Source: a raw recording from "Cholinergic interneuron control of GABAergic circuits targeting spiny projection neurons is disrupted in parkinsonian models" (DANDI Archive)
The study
In the striatum, cholinergic interneurons release acetylcholine, which acts on GABAergic interneurons that regulate spiny projection neurons. The authors compare this circuit in healthy mice and mouse models of Parkinson's disease.

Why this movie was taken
It is one of many repeated trials, in several fields, slices and mice, collected to compare electrically evoked acetylcholine release between control and model mice. This is a Parkinson's-model mouse (male C57BL/6; keywords list dopamine depletion), mouse 1, slice 1, field 3, trial 2, in a live 280 µm sagittal slice. Two-photon imaging (920 nm) of GRAB-ACh3.0, a membrane sensor that brightens when it binds extracellular acetylcholine. Left: fluorescence, fixed contrast. Right: dF/F against the 3 s before the pulse, black -20% to white +150%, more heavily smoothed, dim pixels damped. The field is a disc 50 µm across; black corners and central dot are unscanned; fine flicker is photon noise. 240 frames, about 51 ms apart, 0 to 12.28 s, smoothed over 3 frames, so timing is slightly blurred. One electrical pulse is logged at 4.95 s, from a bipolar electrode outside the field. Motion and bleaching are uncorrected. Any drug in this trial is not stated here. The trial was not chosen for what it shows.

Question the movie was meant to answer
Does the sensor signal change around the single pulse, and if so when, where, how strongly and for how long?

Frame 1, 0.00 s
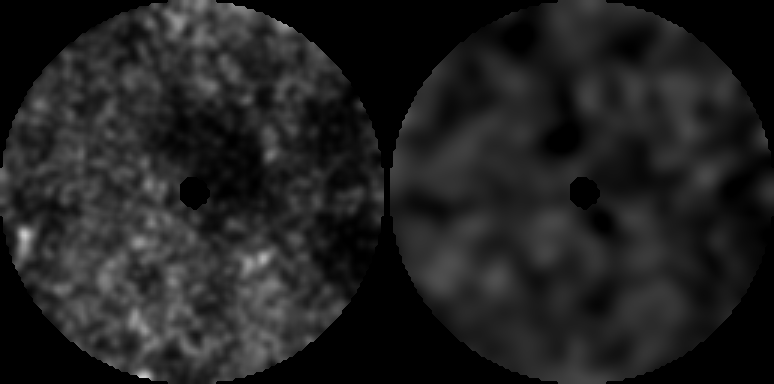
The striatal neuropil here is resting, about five seconds before the pulse. Cholinergic interneurons are only a small percentage of striatal neurons, but their axons branch so densely that release sites probably lie throughout a 50 µm field. In slices many of them fire spontaneously, giving a background acetylcholine tone. Acetylcholinesterase clears the transmitter quickly, and muscarinic autoreceptors restrain further release. Acetylcholine excites several GABAergic interneuron types through nicotinic receptors, and these in turn inhibit spiny projection neurons. Dopamine normally restrains the cholinergic cells through D2 receptors, so its loss in a Parkinson's model could alter release, clearance or autoinhibition. The single pulse will test how much acetylcholine these axons release and how long it persists.

GRAB-ACh3.0, built on a muscarinic receptor, sits in cell membranes and outlines a fine, mottled mesh, probably intermingled dendrites, axons and other processes. The dim areas beside the centre and along one flank contain little sensor membrane and may be cell bodies, fibre bundles or a vessel. The sensor shows no organised release: dF/F stays low, and its weak patches are within what photon noise could produce. Resting brightness mixes sensor expression with occupancy, so it cannot reveal the absolute acetylcholine level.

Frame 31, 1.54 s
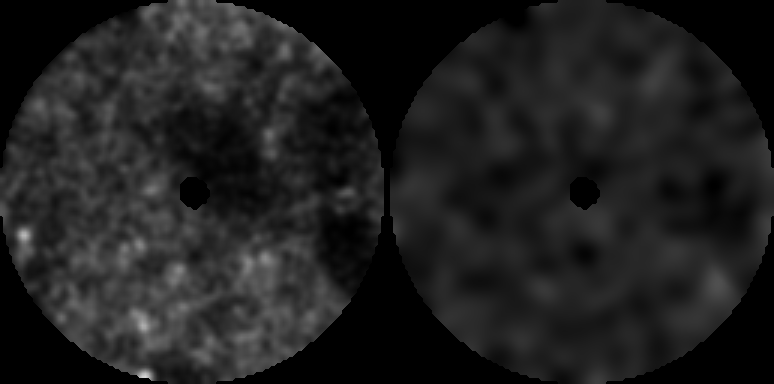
The cholinergic axons produce no resolvable release event over these 1.5 seconds, so net extracellular acetylcholine appears roughly steady across the neuropil. GRAB-ACh3.0 dF/F averages about 4 to 5% in the first third of a second and then settles to about 1 to 2%; this shared slide looks like uncorrected bleaching at the start of illumination, not a falling tone. The faint patches appear in different places from moment to moment instead of growing, spreading or fading from one site as a local release would. This does not mean the axons are silent. If the interneurons are firing spontaneously and out of step, acetylcholinesterase could balance their small releases, leaving a steady tone that dF/F subtracts away, while single-site events could be lost in photon noise.

One process does stand out: between the dim areas on the flank, sensor outlines a ring about 3 µm across for most of the interval. A bright rim around a dimmer core fits sensor in the membrane of a dendrite or other process cut across, though its identity is a guess. Its weaker outline now is probably noise or a slight focus shift, as no lasting local dF/F change accompanies it.

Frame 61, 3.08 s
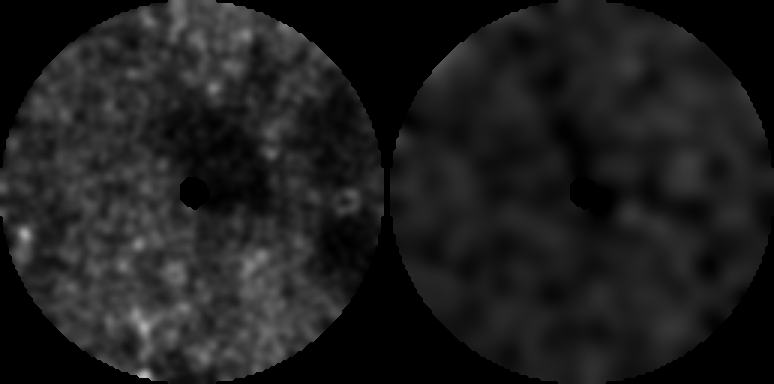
The resting neuropil did not visibly change: no acetylcholine rise or fall stands out, and the faint dF/F patches still shift place from frame to frame without growing or spreading. Most of this stretch belongs to the 3 s baseline, so an average near zero is built in, but a large, brief release shared across the field should still have stood out. The cholinergic axons therefore show no sign of a strong synchronous discharge before the pulse. That fits sparse or out-of-step firing, though silence would look the same. A steadily raised tone, one possible result of losing dopamine's D2 restraint, would also be hidden.

The small ring on the flank is clear again, in the same place and with no sustained dF/F change. Its return supports a fixed, membrane-bounded process whose outline varies with noise or slight focus shifts, and argues against a local acetylcholine signal.

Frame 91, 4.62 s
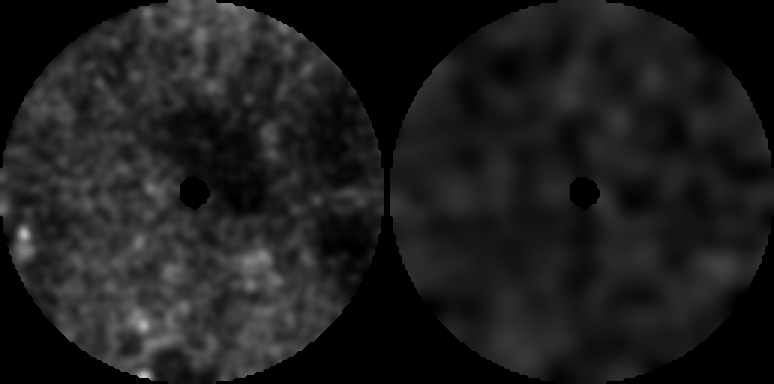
The neuropil stays at rest up to about a third of a second before the pulse, with no release event visible. GRAB-ACh3.0 dF/F flickers in patches that do not persist from one moment to the next. The whole interval lies inside the baseline, so its near-zero average is expected. The average nevertheless sags gently, from about zero to 1-2% below it, which fits slow bleaching better than a falling tone. Release and clearance therefore seem balanced, or release is very low, and this drift is far too small and too slow to imitate a strong response, though it could mask a small change in tone.

No spontaneous field-wide release is seen just before the pulse. Such an event could have depleted vesicles or engaged muscarinic autoreceptors and weakened the evoked release, although steady autoinhibition from background tone remains possible. The ring-shaped process on the flank sharpens, then blurs, without a matching sustained dF/F change, which again fits noise or slight focus shifts.

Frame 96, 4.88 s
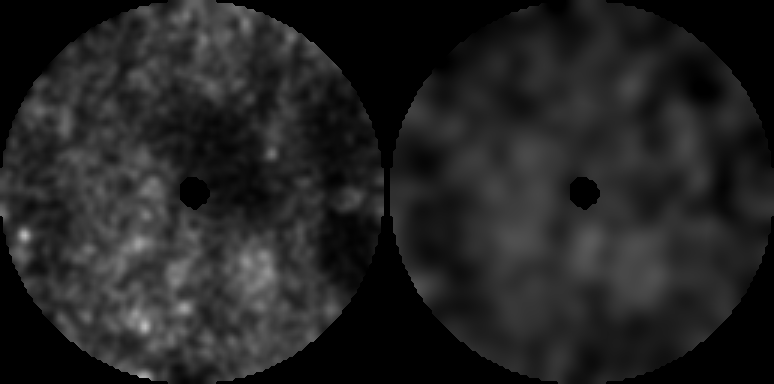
The neuropil stays at rest until 4.83 s. Then, in a single frame at 4.88 s, GRAB-ACh3.0 dF/F rises together across the sensor-rich tissue around the centre, to about 20% on average and 30% or more in the strongest patches, while the rim stays at baseline. Unlike the earlier flicker, this rise is broad, and the same tissue also brightens in raw fluorescence. It is probably the first sign of evoked acetylcholine release. Although the label precedes the logged pulse by about 70 ms, smoothing over three frames can bring the start of the response forward, so this is not good evidence of spontaneous release before the stimulus.

If so, the pulse probably recruited many cholinergic axons at once, directly or through connected fibres, and their release is briefly outrunning acetylcholinesterase. The absence of a rise at the rim is arranged around the scan's own centre, so scan order is a likelier cause than silent axons there, and release sites cannot yet be mapped. The next frames must show whether it grows.

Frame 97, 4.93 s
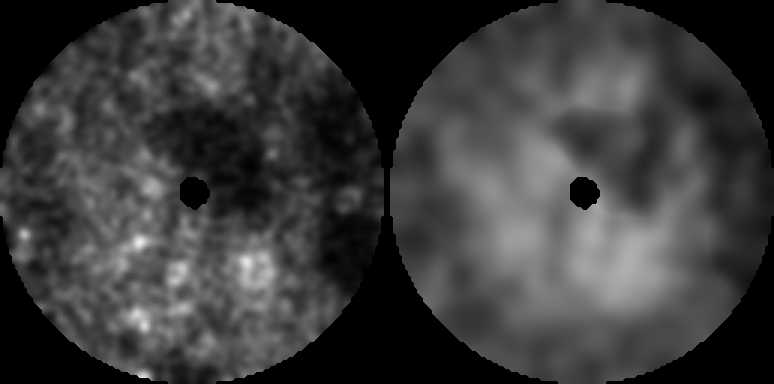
The cholinergic axons are now releasing acetylcholine across most of the field, and release is outrunning acetylcholinesterase. Within one frame, GRAB-ACh3.0 dF/F climbs from about 20% to roughly 65-75% in the sensor-rich neuropil of the inner half of the field, with patches near 90-95%, while tissue nearer the edge reaches only about 30% and the outermost rim about 20-25%. Raw fluorescence brightens in the same pattern. The growth confirms the earlier rise as the leading edge of an evoked response. The label still falls just before the logged pulse, but the three-frame smoothing covers it.

No front crosses from one side: tissue at equal distance from the centre brightens about equally all round, apart from the sensor-poor sector. The fall-off from centre to rim follows the scan's own geometry, so scan order probably explains it better than earlier release in the middle. This fits a pulse that recruits many densely intermingled axons at once, though any spread faster than a frame would be missed. The strongest patches may lie near clusters of release sites or simply have more responsive sensor. The dim areas beside the centre and on the flank gain little fluorescence, fitting cell bodies, fibres or a vessel with little sensor membrane, though damping exaggerates this. This response alone cannot show whether dopamine loss has altered release.

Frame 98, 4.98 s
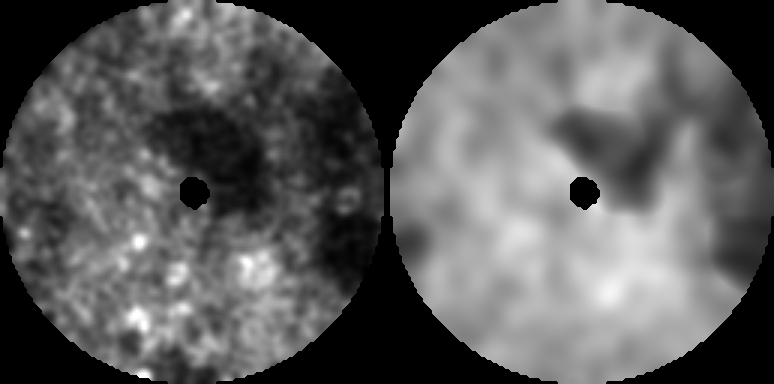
The neuropil is now filled with acetylcholine almost throughout. GRAB-ACh3.0 dF/F has reached about 90-115% across most of the sensor-rich tissue, and near 140% in the strongest patch, between the centre and the rim. The largest catch-up is toward the rim, which climbs from about 20-30% to 75-90%, so its weaker signal earlier was largely a delay. Because that lag was arranged around the scan's own centre, scan order probably explains it better than acetylcholine spreading outward, and axons throughout the field probably released nearly together.

The continued rise need not mean continued release. One pulse probably drives a brief burst of vesicle fusion, while diffusion, sensor binding and the three-frame smoothing stretch the signal. Nicotinic receptors on GABAergic interneurons would be exposed to this surge, though their response is not seen here.

The dim area beside the centre and those on the flank stand out sharply against the responding neuropil because they hold little sensor. Their own faint fluorescence is rising too, so the low dF/F there is partly damping and does not show that acetylcholine is absent.

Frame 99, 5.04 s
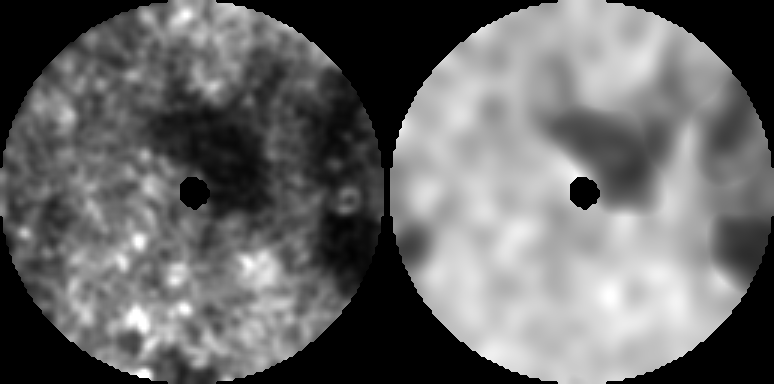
Acetylcholine binding is approaching its peak across the neuropil. GRAB-ACh3.0 dF/F has barely changed near the centre, at about 95-110%, while the rim has risen from about 75-90% to about 100-115% and now matches it. This levelling supports near-simultaneous release across the field, with the rim's lag coming mainly from scan order and smoothing. The plateau near the centre suggests that new binding is about balanced by unbinding as acetylcholinesterase and diffusion remove transmitter; release itself may already be over. The strongest patch reaches the display ceiling near 150%, so its true peak could be higher.

On the flank, the tissue around the small ring-shaped process now responds more, to perhaps 60%, separating two weakly responding dim areas. Sensor-bearing membrane there is probably reached by acetylcholine too, and the ring's clearer outline may now partly reflect binding. The dim area beside the centre shows only about 50% dF/F, but its raw fluorescence has risen by roughly 70% of its own low baseline and in step with the neuropil. That fits a sensor-poor structure, perhaps a cell body with a little sensor or out-of-focus signal from its surroundings, and not a region that acetylcholine fails to reach.

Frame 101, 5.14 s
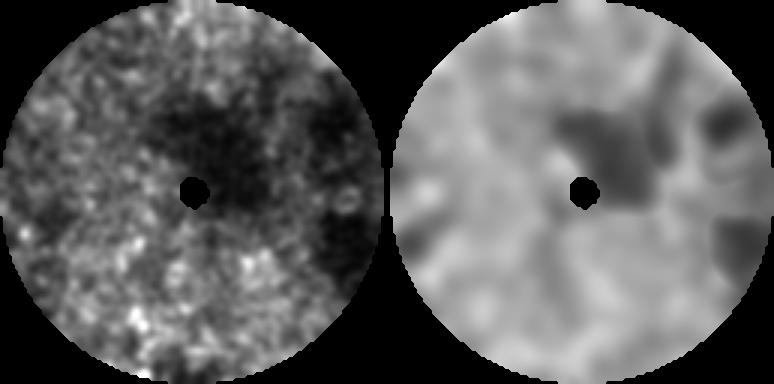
The neuropil has passed its acetylcholine peak and begun to recover. After topping out around 5.04 s, about 0.1 s after the pulse, GRAB-ACh3.0 dF/F falls over two successive frames, from roughly 100-120% to 80-100% across most sensor-rich tissue, and raw fluorescence dims there too. Unbinding now exceeds new binding, so the cholinergic axons have probably stopped or sharply reduced release while acetylcholinesterase and diffusion remove transmitter. The sensor must also let acetylcholine go, so free transmitter has probably fallen faster than the signal.

The decline is broad, with no retreating front, which fits acetylcholinesterase working throughout the tissue. Centre and rim now stand at the same level, about 85-90%, so the difference during the rise has gone, as expected if it came from scan order and not from stronger release in one zone. The patch that touched the ceiling drops to about 115%, so part of its extreme value was probably noise. The dim areas stay low in dF/F, with no delayed filling. How long the tail lasts cannot be judged yet.

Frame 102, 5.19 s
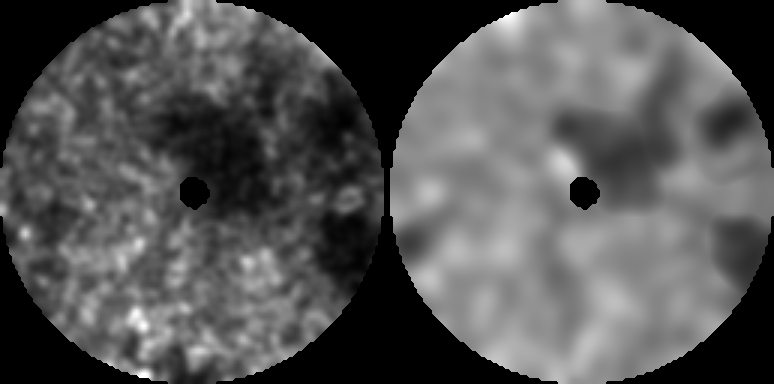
Acetylcholine continues to clear from the neuropil, with no sign of a second wave of release. GRAB-ACh3.0 dF/F drops again in this single frame, from about 80-100% to roughly 65-85% across most sensor-rich tissue. About 0.15 s after its peak, the signal has lost around a third of its height. Sensor unbinding probably sets part of this pace, so free transmitter may already be much lower, and the rate cannot be read directly as acetylcholinesterase activity.

The fall remains broad and does not retreat from one side, again fitting clearance throughout the tissue. It is slightly uneven: a narrow band running from the centre toward the rim stays lower than its surroundings, perhaps marking a process with less responsive sensor. A small patch beside the centre stays near 110-120%, but one spot at the edge of the unscanned area is weak evidence for prolonged local release. The sensor-poor areas remain low.

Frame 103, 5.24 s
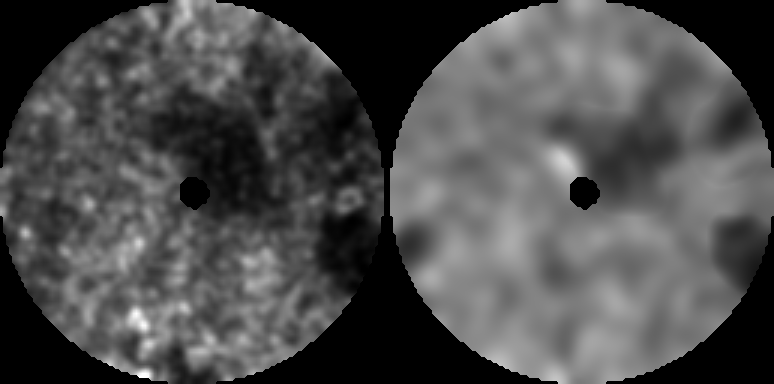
Acetylcholine is still clearing across the whole neuropil, and no new release interrupts the fall. GRAB-ACh3.0 dF/F slips from about 65-85% to roughly 55-75% in most sensor-rich tissue, so about 0.2 s after its peak the signal retains about three-fifths of its height. This step looks slightly smaller than the last, as expected if the signal is decaying toward baseline, though one frame cannot establish the time course. Sensor unbinding probably still stretches the decline beyond the lifetime of free transmitter.

The small patch beside the centre stays near 120% while its surroundings fall. Locally prolonged acetylcholine is possible, but neighbouring frames share data through smoothing, and the patch borders both sensor-poor tissue and the unscanned spot, where noise or a slight shift could inflate dF/F. The lower band noted before has broken up, leaving mainly one dim spot, which weakens my suggestion of a continuous process.

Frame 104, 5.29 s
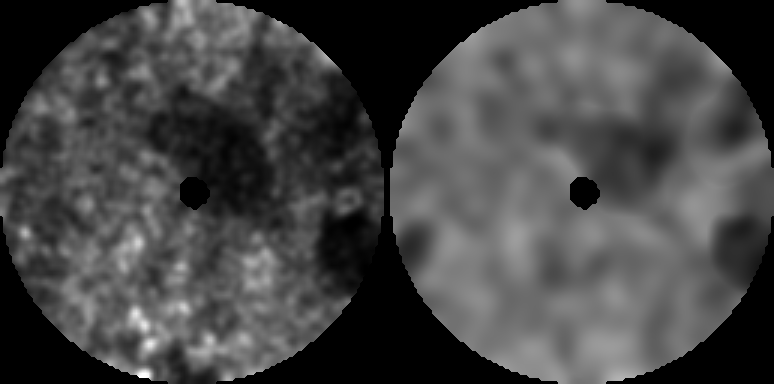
Acetylcholine keeps clearing from the neuropil about a quarter of a second after its peak, still with no second release. GRAB-ACh3.0 dF/F eases from about 55-75% to roughly 45-65% across most sensor-rich tissue, about half the peak. The step is slightly smaller than the two or three before it, but each frame still removes about 15% of what was there, as in a simple exponential decay. Both sensor unbinding and clearance probably shape it: in other striatal slices, inhibiting acetylcholinesterase markedly lengthened the same sensor's single-pulse signal without changing its peak (PMC13449880). Continued low-level release cannot be excluded.

The small patch beside the centre collapses in this one frame, from near 120% to about 70-75%, close to its surroundings. So abrupt a loss argues against the locally prolonged acetylcholine I considered earlier: one noisy raw frame spread by the three-frame smoothing would give much the same brief persistence. Other brighter and darker mottling also shifts, so no site is shown to hold transmitter longer. The sensor-poor areas stay low.

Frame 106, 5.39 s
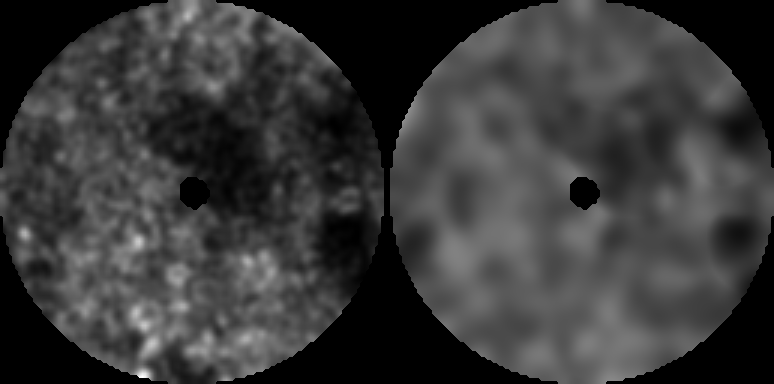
Acetylcholine signalling keeps subsiding across the neuropil, now about 0.35 s after its peak, and no further release is evident. GRAB-ACh3.0 dF/F falls over two successive frames, from about 45-65% to roughly 30-50% in most sensor-rich tissue, so around a third to two-fifths of the peak remains. Its per-frame loss is smaller than just after the peak, while the fraction lost stays near a sixth, as in an exponential decay. Sensor unbinding and clearance by acetylcholinesterase and diffusion could both be setting this pace, and the signal alone cannot separate them.

The neuropil above and beside the central sensor-poor area drops to perhaps 20-35%, so that area's edge blurs as its surroundings approach its own low response. A streak between it and the flank stays near 50%. This unevenness could mean local differences in clearance or sensor response, but as the signal shrinks, photon noise makes up more of the pattern, so lasting hot spots cannot be claimed. The ring-shaped process remains visible in raw fluorescence as the response fades, so its outline does not depend on strong evoked binding.

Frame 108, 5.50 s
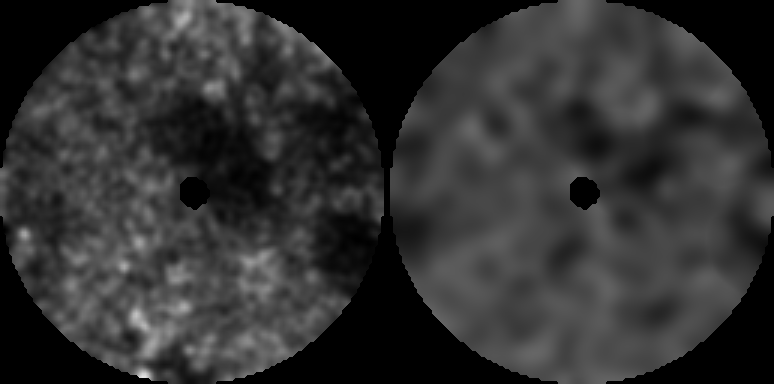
Acetylcholine signalling continues to fade across the neuropil, about 0.45 s after its peak, and the cholinergic axons show no second release. GRAB-ACh3.0 dF/F falls over two successive frames, from about 30-50% to roughly 20-35% in most sensor-rich tissue, leaving around a quarter of the peak. The loss per frame is now only 5 to 6 percentage points, against about 11-12 early in the fall, so the slowing decay is clearer. Clearance and sensor unbinding probably share in this tail, though weak continuing release could contribute.

The streak between the central sensor-poor area and the flank drops to about 30-35%, close to other neuropil, so it did not mark a lasting site of acetylcholine. A small low spot on the opposite side persists through the interval, but overlapping smoothing makes that weak evidence for a non-responding process. The neuropil remains above baseline, so recovery is incomplete.

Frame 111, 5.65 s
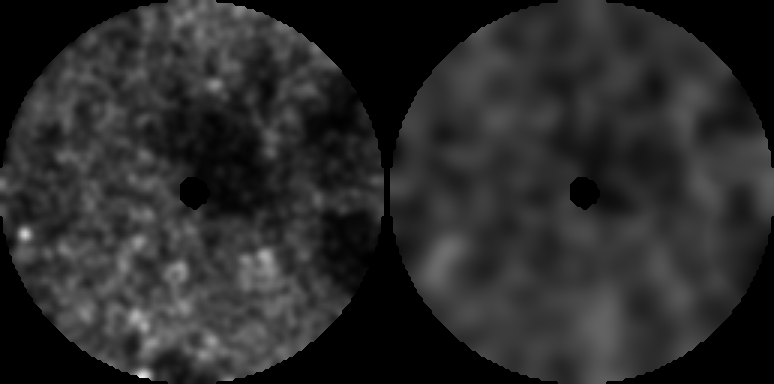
The neuropil is moving closer to its resting state, about 0.6 s after the acetylcholine peak, with no sign of renewed field-wide release. GRAB-ACh3.0 dF/F eases over three successive frames from about 20-35% to roughly 10-25% in most sensor-rich tissue, perhaps a sixth of the peak. Each frame now removes only a few percentage points, extending the slowing decay. The remainder could reflect slow clearance, sensor unbinding or weak ongoing release.

One patch near the rim, on the side away from the flank's dim areas, stands out at about 50% in the last two frames. A small local release is possible, but overlapping smoothing makes two frames weak evidence, and it neither grows nor spreads. The small low spot noted earlier on that side has dissolved, so it was probably noise and not a non-responding process. The central sensor-poor area still reads lower than its surroundings, at about 3% against about 15%, so its small signal has reached baseline while the neuropil stays slightly raised.

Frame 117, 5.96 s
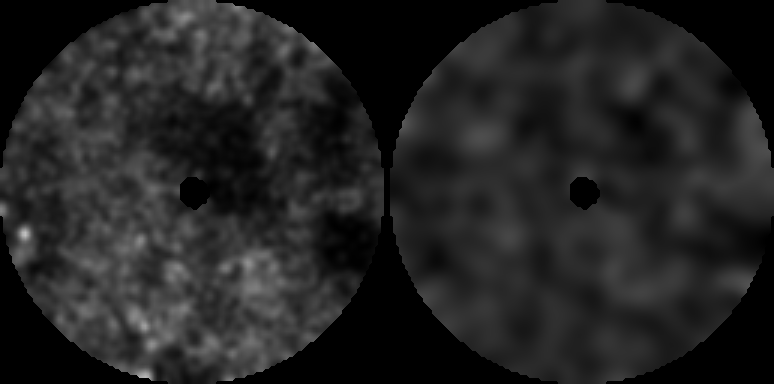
The neuropil has almost returned to its resting acetylcholine signal, about 0.9 s after the peak, and the cholinergic axons show no second field-wide release. Over six frames GRAB-ACh3.0 dF/F slides from about 10-25% to roughly 0-15% across most sensor-rich tissue, averaging about 6% and approaching the pre-pulse flicker. The loss per frame is too small to follow singly, so the slowing decay has flattened into a shallow tail. Slow clearance, sensor unbinding or a slightly raised tone could each explain the remainder. Bleaching could not, because the field was drifting slowly downward before the pulse.

The patch near the rim that stood out at 5.65 s weakens over two frames and is gone by 5.75 s, so it was probably noise and not local release. A brighter streak appears around the ring-shaped process on the flank near 5.91 s, but it shifts and softens by the next frame; in tissue with so little sensor, that is not evidence of release.

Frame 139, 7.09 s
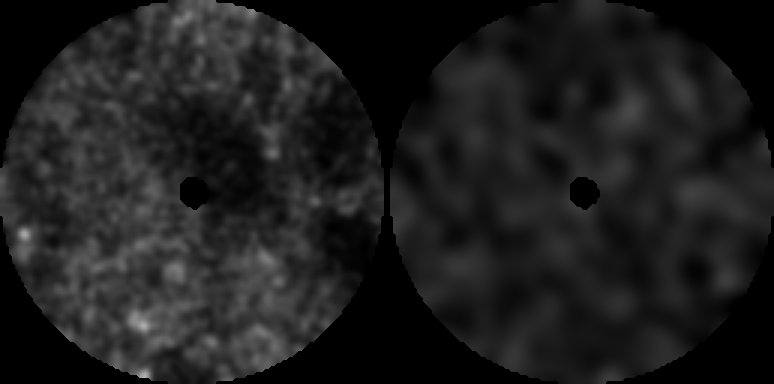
The neuropil completes its return to the resting acetylcholine signal during this interval. GRAB-ACh3.0 dF/F averages about 5% until roughly 1.3 s after the peak, then sinks to zero by about 1.8 s, while its faint patches change place from moment to moment as they did before the pulse. The strong part of the response therefore lasted under 1 s, with a faint tail beyond it. Clearance has restored the pre-pulse balance, at least within what this sensor resolves.

The cholinergic axons show neither a rebound release nor an obvious field-wide dip below the slow downward drift already present before the pulse. In other slices, cholinergic interneurons pause after a thalamically driven burst, and dopamine acting on D2 receptors promotes that pause (PMC12187130). The absence of a dip could mean little pause, as dopamine loss might produce, but low background tone, slow drift or a dip smaller than the noise would look the same.

The ring-shaped process remains in place without a sustained dF/F change, which again marks it as structure.

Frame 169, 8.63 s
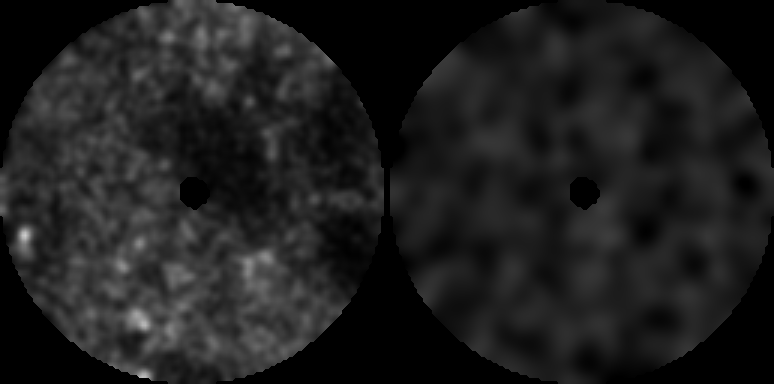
The neuropil did not visibly change: its acetylcholine signal stays at the resting level from about 2 to 3.6 s after the peak. GRAB-ACh3.0 dF/F hovers near zero, and its light and dark patches, including one beside the centre at 8.38 s, do not persist or spread. An event as large and long as the evoked one would have been obvious, so the cholinergic axons show no late, field-wide second release. GABAergic interneurons excited by the pulse may still be influencing the cholinergic cells, but no synchronized rebound reaches the sensor here. Whether the axons have recovered their full ability to release is unknown, as no second pulse tests it.

The scattered dark spots shift place and do not form a shared dip, so they are not evidence of a cholinergic pause. The ring-shaped process sharpens and blurs repeatedly without a lasting dF/F change, again fitting noise or small focus shifts.

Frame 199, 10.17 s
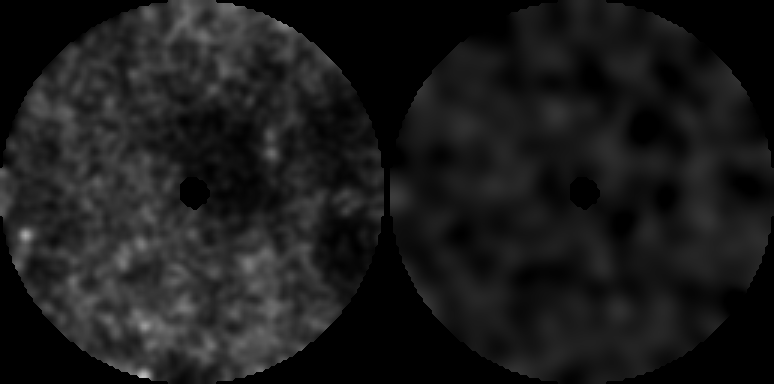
The neuropil shows no release event from about 3.6 to 5.1 s after the peak. A small patch beside the unscanned centre reaches nearly 50% at 9.66 s but is gone by 9.92 s. It borders sensor-poor tissue, where noise is easily exaggerated, so it is weak evidence for local release. The cholinergic axons show no late field-wide discharge, and the surge has left no raised tone large enough to resolve.

Averaged over the field, GRAB-ACh3.0 dF/F lies about 3% below baseline, and about 5% below at 10.17 s. This is a real dimming, larger than the flicker of the field average, but it continues the gentle downward slide present before the pulse and goes no faster. Bleaching is therefore the likeliest cause, although a small fall in tone cannot be excluded, and it is not evidence of a cholinergic pause. The recording still supports one transient that is mostly over within about 1 s, followed by sustained recovery. It says nothing about whether dopamine loss has altered the absolute resting level.

